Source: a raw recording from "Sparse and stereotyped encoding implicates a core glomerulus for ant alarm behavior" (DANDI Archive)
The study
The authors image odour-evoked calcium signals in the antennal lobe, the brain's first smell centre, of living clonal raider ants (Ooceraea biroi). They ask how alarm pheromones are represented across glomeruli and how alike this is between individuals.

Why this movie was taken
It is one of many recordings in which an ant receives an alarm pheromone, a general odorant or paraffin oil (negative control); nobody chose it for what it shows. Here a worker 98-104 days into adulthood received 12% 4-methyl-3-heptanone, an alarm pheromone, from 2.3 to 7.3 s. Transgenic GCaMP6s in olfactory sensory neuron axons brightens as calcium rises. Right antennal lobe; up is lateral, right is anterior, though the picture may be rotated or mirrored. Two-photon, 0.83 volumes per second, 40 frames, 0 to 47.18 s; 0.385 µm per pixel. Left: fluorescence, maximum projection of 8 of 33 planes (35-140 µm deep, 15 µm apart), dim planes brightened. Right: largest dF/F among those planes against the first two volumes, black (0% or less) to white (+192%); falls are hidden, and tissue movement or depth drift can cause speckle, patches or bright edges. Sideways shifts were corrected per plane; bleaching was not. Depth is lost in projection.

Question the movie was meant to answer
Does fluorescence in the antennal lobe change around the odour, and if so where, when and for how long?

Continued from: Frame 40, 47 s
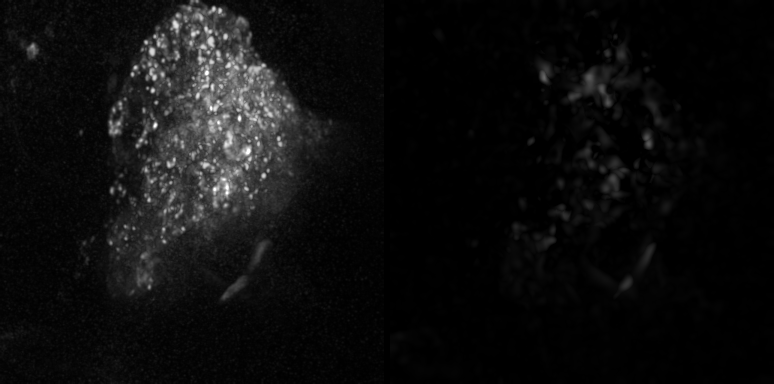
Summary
Olfactory sensory axons carry odour signals from the antenna into antennal lobe glomeruli. Spikes let calcium into their terminals, and GCaMP6s reports it; the partner neurons are unlabelled. At 0 s the terminals rested, and through the first two volumes after odour onset, at 2 and 4 s, little changed. From 5 s fluorescence rose in patches while the anatomy itself rearranged, so the brain had probably moved in depth. Patches were exchanged within one volume at 5-8 s. Broad rises recurred at 17, 21 and 39 s without new odour, the one at 21 s the largest of all; that at 39 s reversed within a volume.

The lower central bar behaved differently. It climbed steadily from 5 s to a peak near 117% at 11 s, stayed above 90% until 19 s, and fell to about half its peak by 22-30 s and to 10-17% after 40 s, with little relation to the rocking. The patch just above it rose by 8-10 s and faded after 24 s. The upper posterior spot mostly followed its granule clump, dimming at 30 s and flaring at 39 s. Around 40-41 s two upper central patches strengthened, and they remained at 47 s.

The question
Yes, fluorescence changed, and part of the change is probably odour-evoked. The broad signal at 6-8 s and later is mainly displaced tissue. The lower central bar is the best-supported response: it rose during and just after the odour, lasted more than 20 s above half its peak, and declined between 30 and 40 s although the lobe's anatomy was well matched and mean lobe fluorescence was level, so bleaching is not the cause. In a second 12% recording of this ant, the same bar and the patch above it brightened at 7-10 s, at the same places to within about 2 µm, while most of the lobe was quiet. A 0.75% recording of this ant showed neither in its steadier volumes at 10-13 s. The upper posterior spot also brightened in the 12% repeat, but here movement alone could produce it. The exact onset and duration remain uncertain, because movement distorts both and no paraffin oil trial was compared.

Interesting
1. The response is slow, peaking about 4 s after the odour ended. Odorant may linger at the antenna, or these neurons may keep firing. In carpenter ant projection neurons some responses also peak after offset or keep a prolonged tonic part (PMC2841603). My confidence is moderate that the slowness is real, low for its cause. Measuring odour concentration at the antenna and varying pulse length would test it.

2. The lower central bar became an arc or partial ring around a rounded structure, as at 30 s. It is probably the terminal layer of one active glomerulus, perhaps reshaped by movement of its rim. Confidence is moderate for the response, low for its layered form. Aligning the full stack in three dimensions and adding a calcium-insensitive label would separate these.

3. The brain rocked throughout. The band outside the lobe was already changing shape before the odour, and larger shifts began at 5-6 s; the 0.75% recording also shows large shifts. Alarm pheromone need not be the trigger. Confidence is high for movement, low for its cause. Comparing onset times after paraffin oil, while filming antennae and mouthparts, would test it. Bright puncta that enter and leave the imaged planes turn this movement into false dF/F.

